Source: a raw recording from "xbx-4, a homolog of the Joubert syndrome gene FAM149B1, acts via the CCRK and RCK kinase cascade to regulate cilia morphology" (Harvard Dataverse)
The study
The authors study xbx-4, the worm homolog of the Joubert syndrome gene FAM149B1, in sensory cilia. The deposit holds live movies of GFP-tagged XBX-4 in amphid, phasmid and AWA cilia, in wild type and dyf-18 mutants (DYF-18 is the worm CCRK kinase), with kymographs and particle velocities.

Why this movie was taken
It is one of many recordings made for kymographs of XBX-4 in cilia. It shows the tail of a live dyf-18 mutant, imaged at the phasmid cilia. Grey is XBX-4::GFP, expressed from the xbx-4 promoter (promoter and tag order inferred from the file name); dendrites and autofluorescence may also appear. One channel, one focal plane, so anything leaving focus is lost. 248 frames, 0.301 s apart, 0 to 74.3 s; 512 x 512 px, 0.133 µm per pixel (about 68 µm across). No stimulus recorded; age, immobilisation and orientation unknown. Lightly smoothed, fixed contrast with gamma 0.5, no bleach correction; brightest spots may clip. Probably motion-aligned, so shifting black edges and whole-image jumps or rotations may be artefacts. The deposit includes recordings filed as not moving or discarded; this one's category is not stated.

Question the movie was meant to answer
Where is XBX-4::GFP in phasmid cilia without normal DYF-18, and do any particles move along them, in which direction and how fast?

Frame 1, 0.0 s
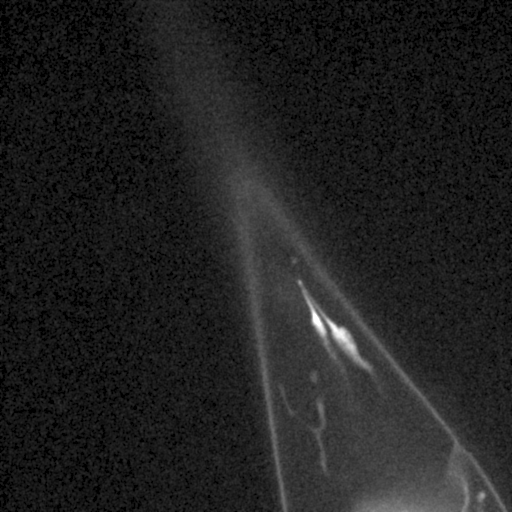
The phasmid is a paired sense organ in the tail. On each side, the neurons PHA and PHB send dendrites rearward, and each dendrite ends in a cilium bundled with its partner in a glia-lined channel. Intraflagellar transport (IFT) builds these cilia: kinesin-II and OSM-3 carry cargo tipward along the axoneme, and dynein returns it to the base. In other work, the CCRK kinase DYF-18 activates the MAK-family kinase DYF-5, and losing either lengthens cilia through changes in IFT and microtubule stability (PMC9391949). The recording asks where XBX-4 resides without normal DYF-18, and whether it travels.

XBX-4::GFP marks two neighbouring endings, probably PHA and PHB of one side. It is brightest in two swellings, probably the ciliary bases and distal dendrites, with clipping confined to the core of the smaller one. From these, thin cilia converge toward the tail tip, visible for about 4 µm from the smaller swelling and 6 µm from the larger, with a small brighter spot at the distal end; dimmer dendrites trail toward the body. Wild-type phasmid cilia are about 8 µm long with a base compartment of about 1 µm (PMC11043347), so part of each cilium may lie inside its swelling or slope out of the plane. XBX-4 can therefore enter the mutant cilia, yet much of it sits at or below the base. The larger swelling may reflect protein build-up, but overexpression or dendrite shape could also explain it. The fainter branched lines nearer the midline are unidentified. One frame cannot show transport.

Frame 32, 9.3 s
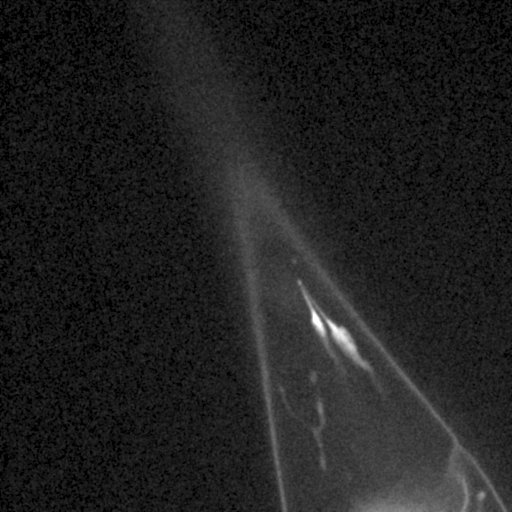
The two phasmid endings hold a steady distribution of XBX-4 over these nine seconds. The protein stays brightest in the two basal swellings, remains along both thin cilia, and keeps its small spot at the distal end. None of these pools grows or shifts along the axoneme. Both swellings and the unidentified midline processes dim together by about 5–10%, which fits bleaching rather than protein leaving one compartment.

This stability does not rule out transport. In wild-type phasmid cilia, IFT moves at roughly 0.8–1.2 µm/s tipward and 1.3–1.7 µm/s back (PMC3112216, PMC5331336), so a train could cross cilia this short within the interval, and balanced entry and return would leave the overall pattern unchanged. Alternatively, most XBX-4 here may be retained at the base and tip, or diffuse without forming visible trains. Followed frame by frame, neither cilium shows a particle running steadily in one direction, so the large pools do not redistribute over seconds; this cannot by itself be attributed to loss of DYF-18.

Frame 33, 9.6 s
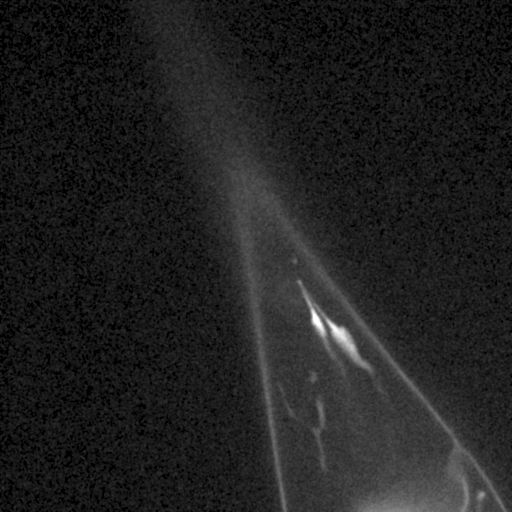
XBX-4 keeps the same distribution in both phasmid endings across this single 0.3 s step: the basal swellings remain its main pools, and the thin cilia still carry a weaker signal to their distal end. The distal spot stands out slightly less from its cilium, but by no more than it varies from frame to frame around this time. This is therefore not evidence that XBX-4 left the tip, nor that the tail tilted.

At wild-type IFT speeds, a train would advance only about 0.25–0.5 µm here. No discrete particle makes such a step visibly, but a faint train could be hidden in the continuous ciliary signal. This pair therefore neither demonstrates nor excludes transport without normal DYF-18.

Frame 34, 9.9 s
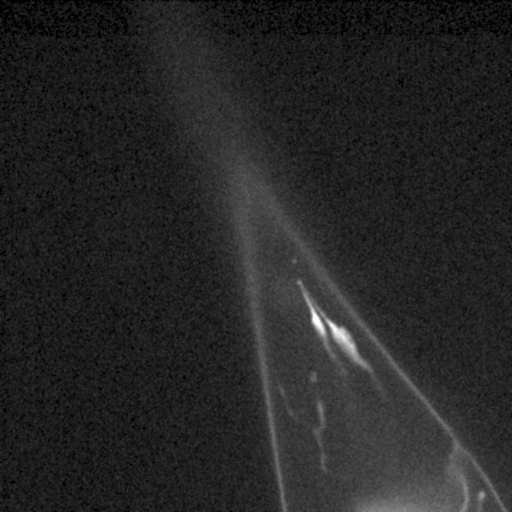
XBX-4 stays in the same places over this 0.3 s step: mostly in the two basal swellings, with a weaker signal along both thin cilia to their distal end. The distal spot stands out again by about the amount it had faded at 9.6 s, so both changes are within the ordinary frame-to-frame variation and need no movement of XBX-4 or of the tail.

The cilium of the larger ending and the dendrite behind the smaller swelling look clearer. This one frame is smoother than its neighbours and brighter even outside the worm, probably from image alignment, so the clearer outlines are not a new supply of XBX-4. No discrete particle visibly advances in either direction, so transport without normal DYF-18 remains unresolved.

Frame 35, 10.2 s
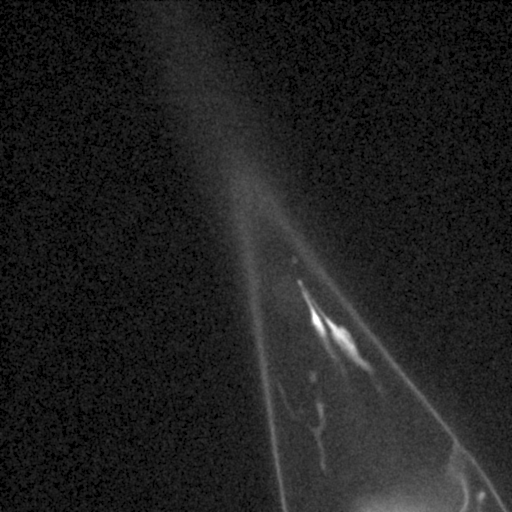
XBX-4 stays in place over this 0.3 s step: both basal swellings remain the main pools, a weaker signal runs along the two cilia, and the distal spot persists. The dendrite behind the smaller swelling looks fainter than at 9.9 s, but only because that single smoothed, brighter frame has passed; its signal is back at the level of the frames before it, so the neuron has not remodelled its dendrite or lost protein.

The distal spot lies in the same place in every frame around this time, which suggests a lasting XBX-4 pool at the ciliary end rather than one passing train. That pool could be held there or constantly renewed by arrivals and departures; steady brightness cannot separate these. No discrete particle visibly advances or returns, so transport without normal DYF-18 is still unresolved.

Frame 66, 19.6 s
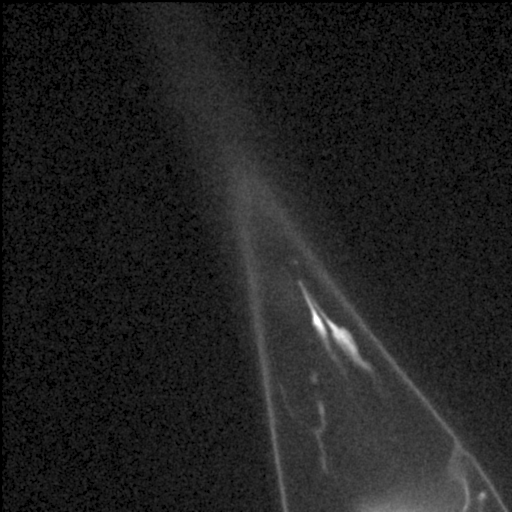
XBX-4 keeps its overall distribution for another nine seconds. Both basal swellings hold their size and position, and the thin cilia still carry the protein continuously to the same distal end, so the mutant cilia neither lengthen nor shorten visibly. The swellings have dimmed by about 11–15% since the start, as have the midline processes, so this looks like bleaching rather than emptying. With IFT, nine seconds would allow a train at wild-type speed to cross the cilium, so any traffic must be roughly balanced or too small to alter these pools.

The one difference is at the ciliary end, where the rounded distal spot now blends into a smooth, tapered cilium. Averaged over the neighbouring frames the spot is still there, about a third brighter than the stretch just before it instead of two thirds. Dynein-driven return or diffusion could have carried some XBX-4 away, but a slight focus or tilt change could do the same. The tip pool suggested at 10.2 s therefore persists, with varying contrast. No particle can be followed in either direction, so transport without normal DYF-18 remains unresolved.

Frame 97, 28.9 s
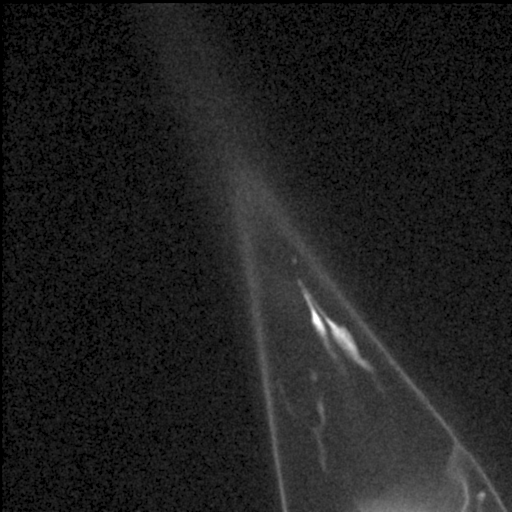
XBX-4 keeps its main pools for another nine seconds: both basal swellings hold their size and place, and the cilia still end where they did. A phasmid cilium therefore neither grows nor shortens measurably here, and the swellings fade only in step with other labelled structures, as bleaching would predict.

The difference lies at the end of the ciliary track, where XBX-4 looks weak and uneven in this frame, while the stretch nearer the base stays bright. The weakness is brief: the tip spot is distinct again within about half a second, and averaged over a few seconds the distal stretch has not faded. IFT trains entering or leaving could vary the protein along a cilium in this way. However, the dendrite behind the smaller swelling became slightly brighter from about 26 s, so a small tilt probably contributes; in other work the last 1–2 µm of a phasmid cilium is often bent out of the focal plane (PMC5331336). No particle can be followed from base to tip or back, so this is not evidence of dynein-driven return, and transport without DYF-18 remains unresolved.

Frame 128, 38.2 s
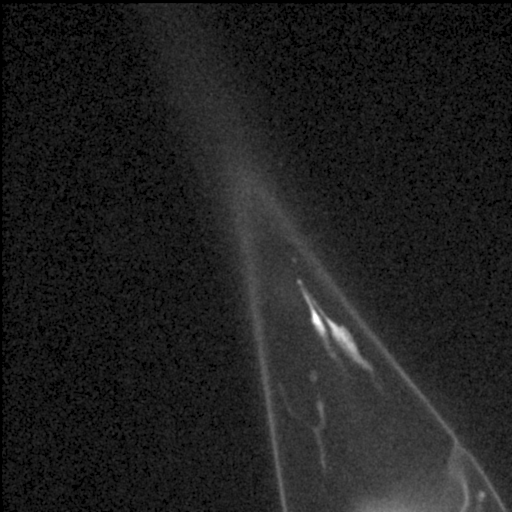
XBX-4 again forms a compact spot at the distal end of the ciliary track, in the same place as before, so the ciliary end has neither advanced nor retreated. The spot brightens for only a second or two around this moment, and averaged over neighbouring frames its contrast differs little from 28.9 s. This is a short fluctuation in a pool that is present throughout, not a refilling. XBX-4 may be retained there, or replenished by IFT or diffusion; no particle can be followed to the tip, so delivery is only a possibility, and a small focus change would look the same.

Both basal swellings persist without growth. They are about 16–23% dimmer than at the start, and the midline processes have dimmed as much, so bleaching explains the loss better than export along the cilia. Transport without normal DYF-18 remains unresolved.

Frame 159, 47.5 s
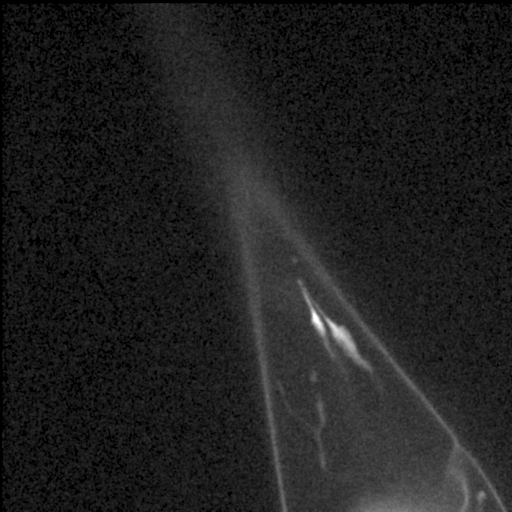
XBX-4 keeps its steady-state layout for another nine seconds. Both basal swellings hold their size and place, both cilia stay filled, and the distal end has not moved. The mutant cilia therefore neither lengthen nor shorten visibly. The swellings are now about 20–27% dimmer than at the start, matching the midline processes, so bleaching accounts for the fall without a net loss of XBX-4 from the base.

The compact tip spot of 38.2 s looks softer here, but it was bright again about 1.5 s earlier, and over neighbouring frames its contrast is the same as at 38.2 s. XBX-4 could be exchanging at the tip through IFT or diffusion, though noise and small tilts can produce swings of this size. The dendrite behind the smaller swelling has not brightened, so there is no sign of a new supply of XBX-4 from the cell body.

No particle can be followed along either cilium, so transport without normal DYF-18 remains unresolved.

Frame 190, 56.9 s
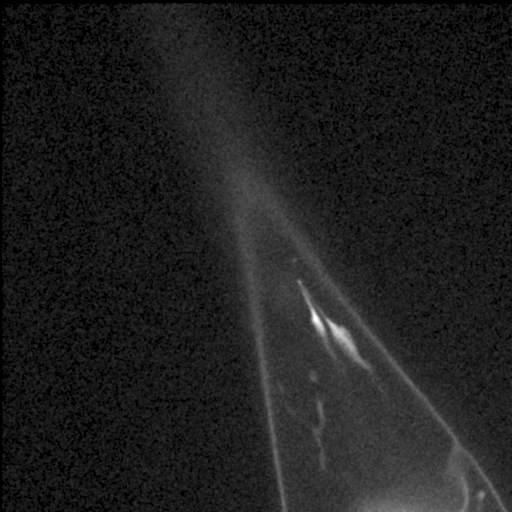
XBX-4 keeps its two large basal pools for another nine seconds, and the ciliary track ends where it did before, so the mutant cilia show no measurable growth or shortening, and the continued fading fits bleaching. A small rounded spot is distinct again at the distal end. Since it keeps its place, some XBX-4 probably sits at the tip throughout, with noise and focus deciding how distinct it looks. Renewal by IFT or diffusion remains possible.

Between about 47.5 and 52 s a faint brightening, roughly a tenth of the local signal, appears to drift along the larger ending's cilium from its distal part to its base at about 1.2 µm/s, close to dynein's retrograde speed in other work. It cannot be picked out in the frames themselves, and equally strong streaks run the other way by chance, so it is at most a candidate.

The thinner cilium from the larger swelling merges with its partner partway along and cannot be followed separately beyond that. Phasmid cilia overlap in their distal segments in other work (PMC5331336), so it may run alongside to the tip or stop short, and the tip spot could belong to one neuron. Transport without normal DYF-18 remains unresolved.

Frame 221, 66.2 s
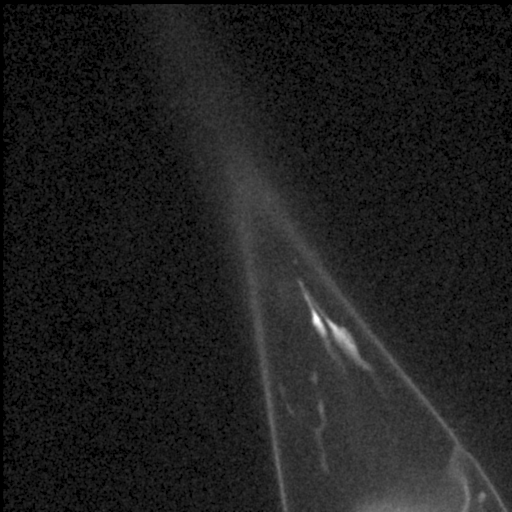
XBX-4 keeps the same distribution for another nine seconds. Both swellings keep their position, the cilia remain filled, and the distal end has stayed within about 0.2 µm of its starting place, so these mutant endings still show no net growth or shortening. The swellings are now about 30–35% dimmer than at the start, as are the midline processes, which fits bleaching rather than emptying. The tip spot looks soft in this frame but is present in its neighbours, and neither dendrite has brightened, so nothing points to export from the tip or new supply from the body.

Brightness alone cannot show that XBX-4 is most concentrated in the swellings. The larger swelling is roughly 1.3–1.5 µm wide, whereas phasmid cilia in other work are only a few tenths of a micrometre thick, so the swelling puts far more cytoplasm in the light path. Retention at the base is possible, but greater volume could explain much of the contrast.

No particle can be followed, so transport without normal DYF-18 remains unresolved.

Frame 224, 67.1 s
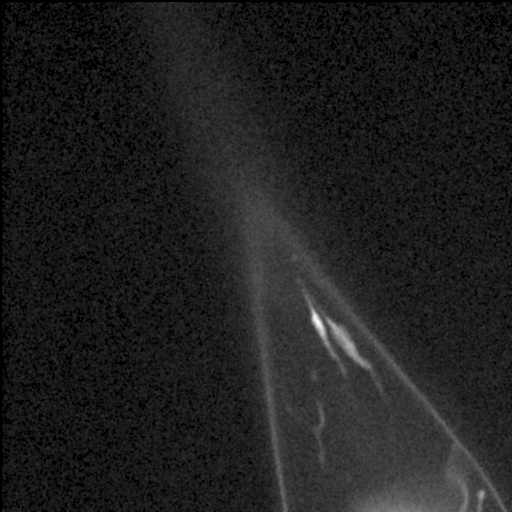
The tail probably tilts or shifts in depth, bringing the phasmid dendrites into focus while the distal cilia leave it. XBX-4 holds its layout until 66.8 s, then within one 0.3 s step both dendrites brighten by 40–50% and sharpen into continuous processes, the tip signal falls by nearly half, the last 1.5–2 µm of the ciliary track fades and the cuticle near the tail tip blurs. The smaller ending's dendrite becomes clear over about 5 µm; filling it in one step would need over 15 µm/s, far beyond IFT. A faint trace remains at the former tip, so the cilium has not retracted. A body-wall muscle twitch could cause the tilt, but this is a guess.

The clearer view shows that XBX-4 extends well into both dendrites, consistent with a pool outside the cilia. The larger swelling loses its shoulder, so its apparent shape depends on the plane.

The last 1–2 µm of a phasmid cilium is commonly bent out of plane in other work (PMC5331336), which would explain why the distal end fades first. No particle can be followed, so transport without normal DYF-18 remains unresolved.

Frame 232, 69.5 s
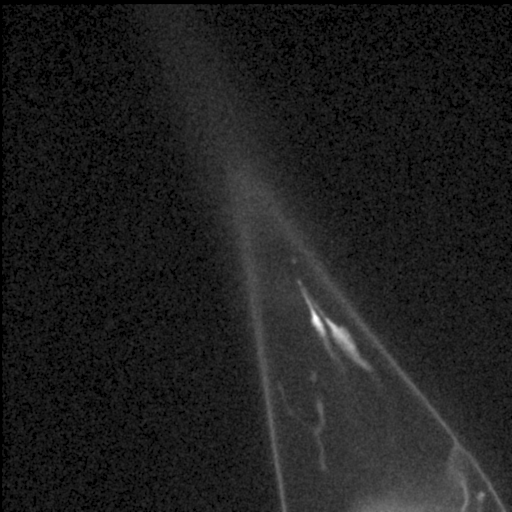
The tail appears to settle back towards its earlier tilt or depth, and the distal cilia return to focus as the dendrites leave it. The tilted view lasts until about 68.9 s, roughly 2 s in all; at 69.2 s the endings are halfway back, and by 69.5 s XBX-4 again marks the distal 1.5–2 µm of the ciliary track, ending in a small spot where the faint trace had been. Refilling that stretch within 0.6 s would need about 2.5–3.3 µm/s, faster than wild-type IFT, and both dendrites dim over the same 0.6 s while the larger swelling regains its shoulder. One movement of the tail explains all of this better than cargo delivery.

The reversal supports the reading that the cilium never retracted and that XBX-4 probably stayed along it throughout. A brief muscle twitch that then relaxed would fit, but drift or handling could do the same. The thinner cilium can again be traced to its partner. No particle can be followed in either direction, so transport without normal DYF-18 remains unresolved.

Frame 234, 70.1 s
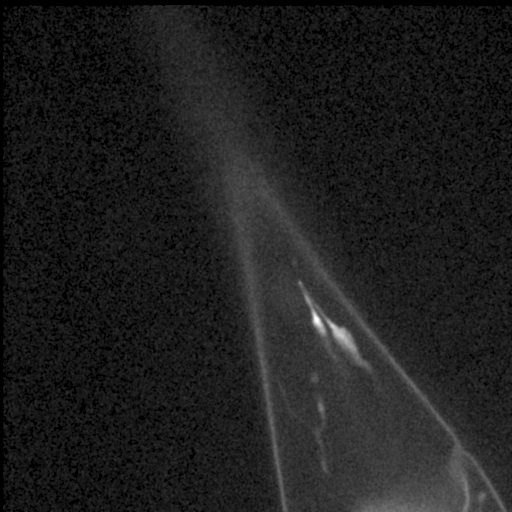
The tail keeps moving the same way and probably passes slightly beyond its earlier tilt or depth, while the phasmid neurons carry XBX-4 in the same arrangement throughout. Over these 0.6 s the thin cilium of the larger ending becomes a clearer, continuous link to its partner, and that swelling's shoulder stands out more. The tip spot becomes brighter than it was just before the tilt, while the dendrite behind the smaller swelling becomes fainter than it was then, and the midline processes break into pieces. These opposite changes across separate structures fit one small tissue movement better than XBX-4 passing from dendrite to cilium.

The tip spot stays in the same place while the separate dot beyond it nearly vanishes. The two therefore probably lie at different depths, and the dot is unlikely to be a continuation of this cilium. The stretch just short of the tip looks weaker than the spot, which could be uneven XBX-4 loading, but focus alone could cause it. No particle can be followed in either direction, so transport without normal DYF-18 remains unresolved.

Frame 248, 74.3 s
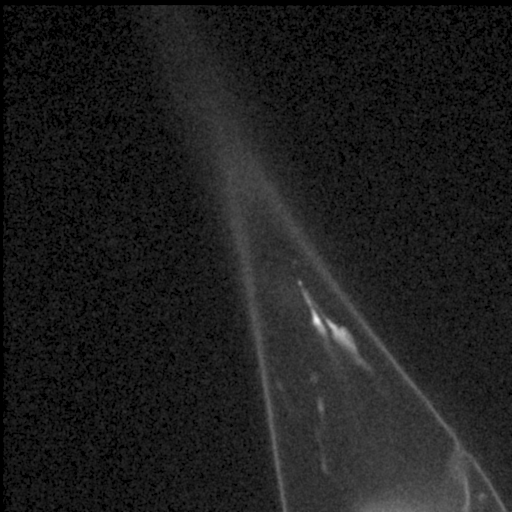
The phasmid endings finish the recording with XBX-4 in the same places as at the start: in both basal swellings, along the cilia and at the same distal end, so the cilia neither lengthened nor shortened measurably over 74 s. The swellings are only about half as bright as at first. Most of that fall was gradual and shared with the midline processes, as bleaching predicts; the last part came after the tilt, when the plane no longer matched the earlier one. The tip spot is rounder, with a weaker stretch between it and the shaft. Over these 4.2 s a train at wild-type IFT speed would cover about 3–7 µm, yet the spot stays put, which favours a resident or constantly renewed tip pool over one passing train. The weaker stretch could reflect less XBX-4 on the distal axoneme, but the larger ending's thin cilium and both dendrites also blur, so the changed plane probably contributes.

XBX-4 can therefore occupy cilia and reach the distal end without normal DYF-18. Following every frame up to the tilt shows no tipward traffic in either cilium and no directed traffic in the smaller one. Artificial trains of a tenth of the local signal, one every few seconds, would have stood out, so frequent bright XBX-4 trains are unlikely there. The larger cilium has a faint, uncertain lean toward base-directed drift. Rare or weaker trains remain possible.

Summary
The phasmid neurons PHA and PHB sense chemicals at the tail through cilia built by IFT: kinesins carry cargo tipward and dynein returns it. In other work, DYF-18 activates DYF-5, and losing either lengthens cilia through changes in IFT and microtubule stability (PMC9391949). In this mutant, XBX-4 marks two endings, probably PHA and PHB of one side. From 0 to 66 s it fills two swellings, probably ciliary bases and distal dendrites, and continues along thin cilia visible for about 4 and 6 µm, which converge. A spot at the distal end is present throughout, varying in contrast but not in place.

Within one 0.3 s step, by 67.1 s, the dendrites come into focus while the distal cilium nearly disappears; the view stays tilted for about 2 s and has largely reversed by 69.5 s. The speed and the simultaneous change in the cuticle favour a brief tail tilt over transport. The layout at 74.3 s matches the start, but the swellings are only about half as bright. By 66 s they had lost 30–35%, in step with unrelated midline processes, as bleaching predicts; the rest followed the tilt. The cilia did not measurably grow or shorten.

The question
Partly answered. Without normal DYF-18, XBX-4 is present in the basal swellings, distal dendrites and cilia, reaching the distal end of at least one. The frames at 0.0, 10.2, 38.2 and 74.3 s show the cilium and tip spot; 67.1 s best shows the dendrites. The swellings' brightness may partly reflect their volume.

For movement, every frame up to the tilt was followed along both cilia. Neither shows tipward traffic, and the smaller shows no directed movement at all. Artificial trains of a tenth of the local signal, moving at 0.5–1.7 µm/s every few seconds, would have stood out in either direction; rarer or fainter ones might not. The larger cilium shows a weak lean toward base-directed drift at roughly 0.7–1.6 µm/s, including a faint band at about 47.5–52 s. It is no stronger than false signals from non-ciliary structures, so I give no speed. The same analysis finds clear tipward XBX-4 movement at about 0.6–0.8 µm/s in one wild-type recording, near the published middle-segment IFT speed (PMC3112216), but a second wild type is unclear, and two other dyf-18 recordings show no clear directed signal. Frequent, bright tipward trains therefore seem to be missing here, but so few recordings cannot establish a DYF-18 effect.

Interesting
1. XBX-4 keeps a tip spot, about 1.4–1.8 times brighter than the stretch before it until the tilt and more in the last frames. It could be held there or delivered as fast as it is removed. The spot is certain; how weak the stretch before it is depends on the plane. Photobleaching the tip in wild type and mutant, with a tip marker and an IFT protein, would measure exchange.

2. The two endings differ: one swelling is about 1.3–1.5 µm wide, with a shoulder, and the other about 0.9–1 µm. This could reflect PHA/PHB identity, a mutant enlargement or overexpression. The width difference is clear and the shoulder depends on tilt. One wild-type recording also shows thickened bases and another dyf-18 recording has narrower ones, so enlargement is not shown to be due to the mutation. Z-stacks with membrane and transition-zone markers, cell-specific labels and endogenous tagging would separate these.

3. Thin midline processes, branched at 0.0 and 38.2 s, carry signal. They may be other cells expressing xbx-4, or autofluorescence. I am confident they exist but not of their identity. Imaging non-transgenic worms and adding neuronal and glial markers would tell.

